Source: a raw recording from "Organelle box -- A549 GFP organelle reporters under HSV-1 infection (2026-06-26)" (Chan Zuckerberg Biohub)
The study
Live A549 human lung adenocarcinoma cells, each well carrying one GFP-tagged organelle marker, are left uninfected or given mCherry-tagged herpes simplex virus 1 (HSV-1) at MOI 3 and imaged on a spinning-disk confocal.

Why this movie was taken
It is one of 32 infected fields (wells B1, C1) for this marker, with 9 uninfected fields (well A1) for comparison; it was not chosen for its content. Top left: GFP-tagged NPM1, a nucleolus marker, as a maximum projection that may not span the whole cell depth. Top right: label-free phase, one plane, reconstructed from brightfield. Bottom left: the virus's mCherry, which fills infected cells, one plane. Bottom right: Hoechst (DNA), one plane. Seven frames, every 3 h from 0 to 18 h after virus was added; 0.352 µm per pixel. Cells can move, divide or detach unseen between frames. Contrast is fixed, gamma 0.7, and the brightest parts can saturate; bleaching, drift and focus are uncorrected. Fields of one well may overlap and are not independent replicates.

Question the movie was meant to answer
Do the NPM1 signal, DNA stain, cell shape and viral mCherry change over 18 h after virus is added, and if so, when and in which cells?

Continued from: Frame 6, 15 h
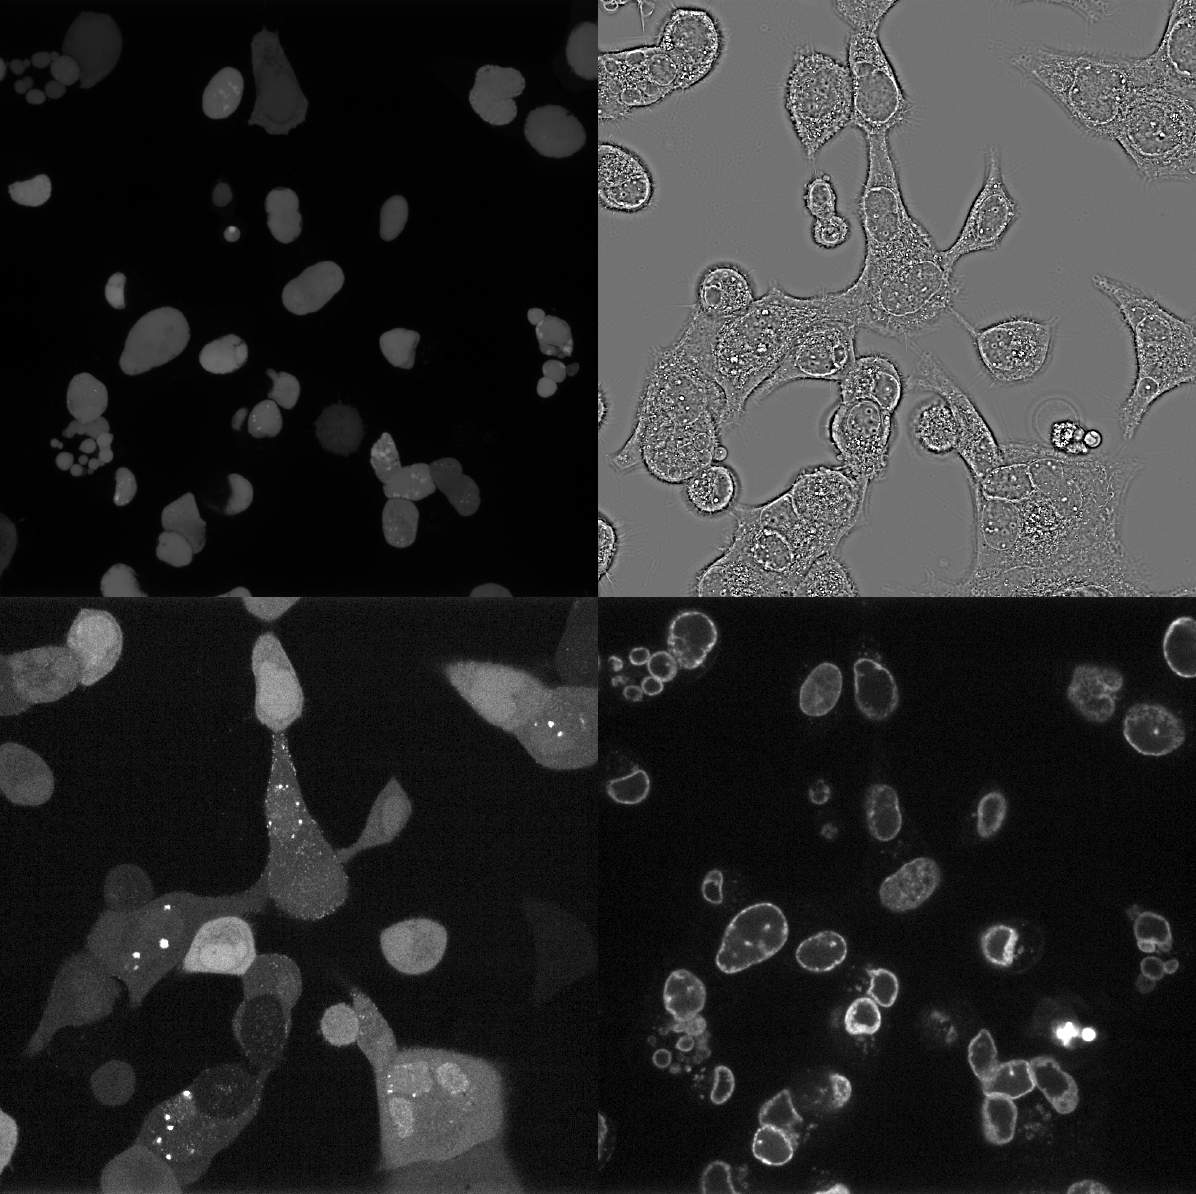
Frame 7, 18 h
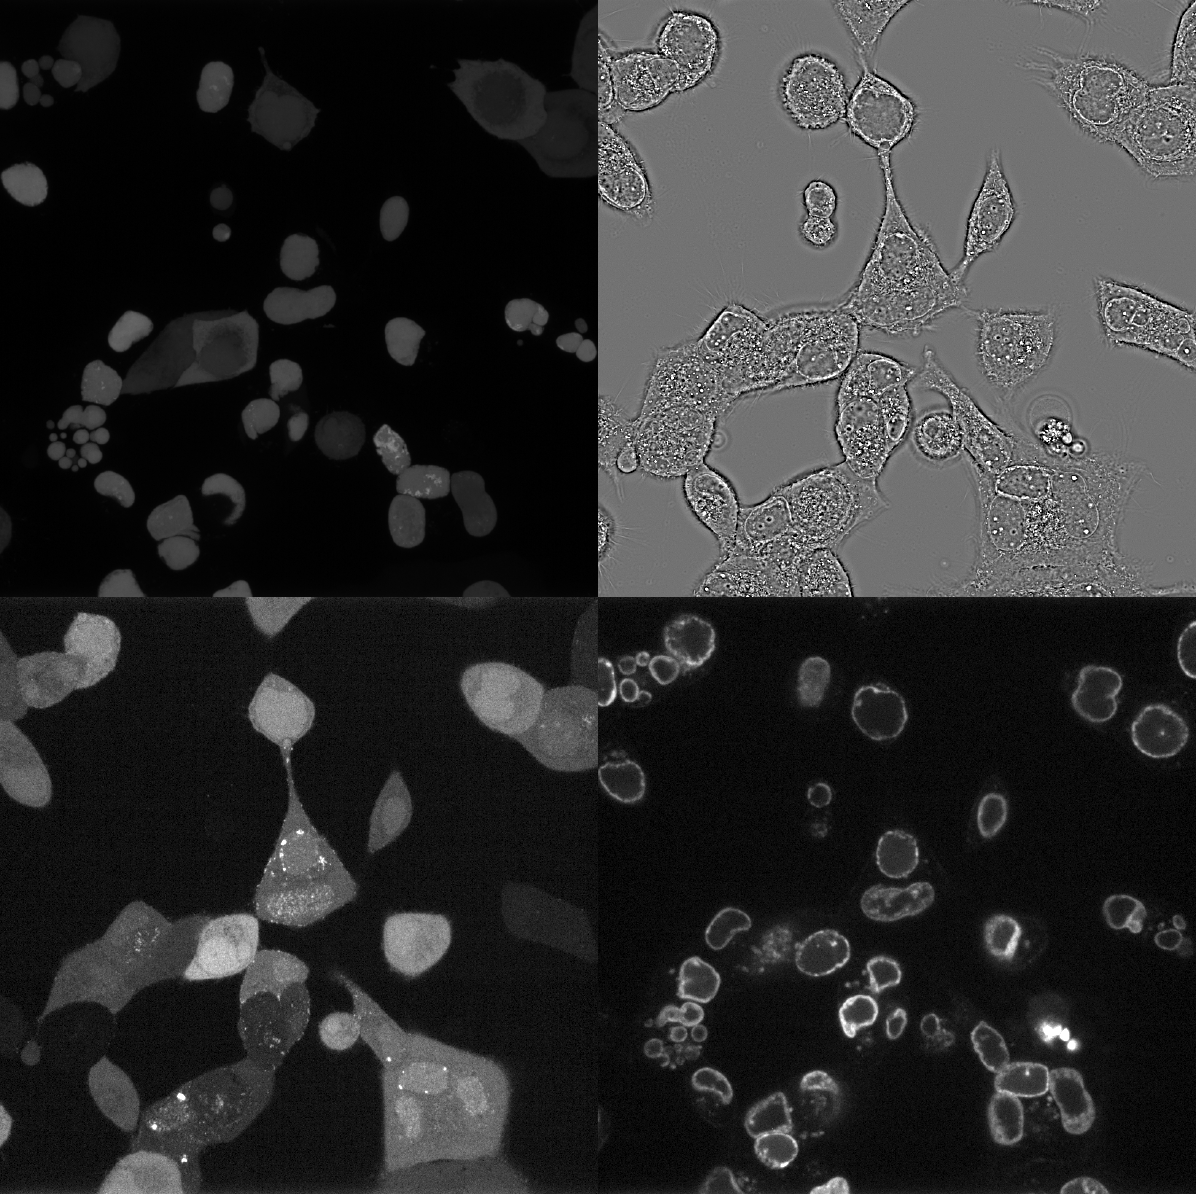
Nuclear confinement of NPM1 is now failing in several more cells. In the upper right pair, NPM1 has shifted from the nuclei to fill both cell bodies, as chromatin that was speckled or lobed has become a smooth rim; the weakly mCherry-positive cell above them has done the same, so strong reporter expression is not required. Beside the long central cell, the strongly mCherry-positive cell now holds more NPM1 in its cytoplasm than in its still-outlined nucleus, suggesting redistribution through a leaky envelope or altered transport. The long central nucleus has lost its rim and bright mCherry foci, leaving scattered Hoechst and faint cell-wide NPM1, probably nuclear collapse.

Below the elongated top cell, the two-nucleus body has contracted. Its upper nucleus is now hollow with mCherry foci around its edge, while fine puncta overlie the lower one; their shared outline strengthens the case for fusion without proving it.

In the sheet, the middle nucleus, uniform at 12 h, now has prominent NPM1 clusters again inside a sharp Hoechst rim, and the nucleus in the tail keeps its own. The two once-dense nuclei have gone the other way, one uniform and one with only specks. Nucleolar dispersal therefore neither strictly follows chromatin displacement nor is always permanent. The mCherry-negative cell beside the top cell has rounded with its DNA still filling the nucleus, so rounding alone does not mark detectable viral expression.

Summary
NPM1 normally concentrates in nucleoli, where ribosomes are assembled. HSV-1 turns the nucleus into a replication site, pushing chromatin outward. At 0 h, lobed nucleoli coexist with already diffuse NPM1, and no viral mCherry is detectable. By 3 h many nucleoli have loosened, and by 6 h many cells have narrowed, blebbed or rounded. mCherry is first clear at 6 h in four cells, reaches roughly a dozen by 9 h, and is in nearly all cells by 15 h.

Chromatin moves to the nuclear rim in the first cells at 6 h and in many by 15 h, probably displaced by replication compartments. The share of nuclei with clear NPM1 clusters falls from about two thirds to under a tenth. One nucleus of the lower right sheet reverses this: uniform at 12 h, it is clustered again by 18 h. From 12 h some cells, mostly strongly mCherry-positive, spread NPM1 through the cell, usually while Hoechst still outlines the nucleus; by 18 h the upper right pair has joined them. The long central nucleus loses its rim, probably by collapse.

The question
Largely answered. All four readouts change. mCherry rises from 6 h, chromatin rims appear from 6 h and are widespread by 15 h, and NPM1 leaves nuclei in a subset of cells at 12–18 h. In three uninfected fields there is no mCherry, about 95% of nuclei keep clear nucleoli throughout, few show rims, and cells spread to near confluence. Nucleolar loosening also appears by 3 h in two other infected fields, so it is linked to virus exposure rather than imaging or culture stress. Cell retraction by 6 h recurs in another field of the same well, but a denser field in a second infected well loosens at the edges only later. Because both changes precede or accompany the first mCherry and include negative cells, they cannot be assigned to viral expression cell by cell, and effects of the inoculum or of the single control well remain possible. Diffuse NPM1 is rare in uninfected cells but already present here at 0 h, so it remains a poor single-cell marker of infection. Three-hour gaps, movement and focus limit single-cell timing.

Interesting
1. At 18 h, NPM1 in the nucleus is only about 0.6 of its cytoplasmic level in the left cell of the upper right pair and in the cell beside the long central one. Leakage alone should equalise it, as it roughly does in the top cell, so export, blocked import or exclusion from replication compartments may contribute. The pattern is clear, the cause uncertain. Test with a lamin marker, an inert nuclear reporter and NPM1 photobleaching.

2. NPM1 clusters return in the middle nucleus of the sheet between 12 and 18 h, while its two once-dense neighbours in the same sheet lose theirs. NPM1 may re-condense on residual nucleolar or viral RNA, or nuclei sharing cytoplasm may be at different stages. The return is clear in one nucleus, its meaning is not, and the projection may miss part of the depth. Test with fibrillarin, nascent rRNA and ICP8 labelling.

3. Neither mCherry onset nor level sets the pace of NPM1 release. The small spindle-shaped cell, mCherry-positive at 6 h and rimmed by 9 h, still holds nuclear NPM1 at 18 h, as does a rounded cell as strongly mCherry-positive as the top cell, which releases it by 12 h. A weakly positive cell at the right edge releases it by 18 h. Viral load, stage or cell state could explain this. The contrast is clear but rests on few cells. Test by faster tracking with genome counts.

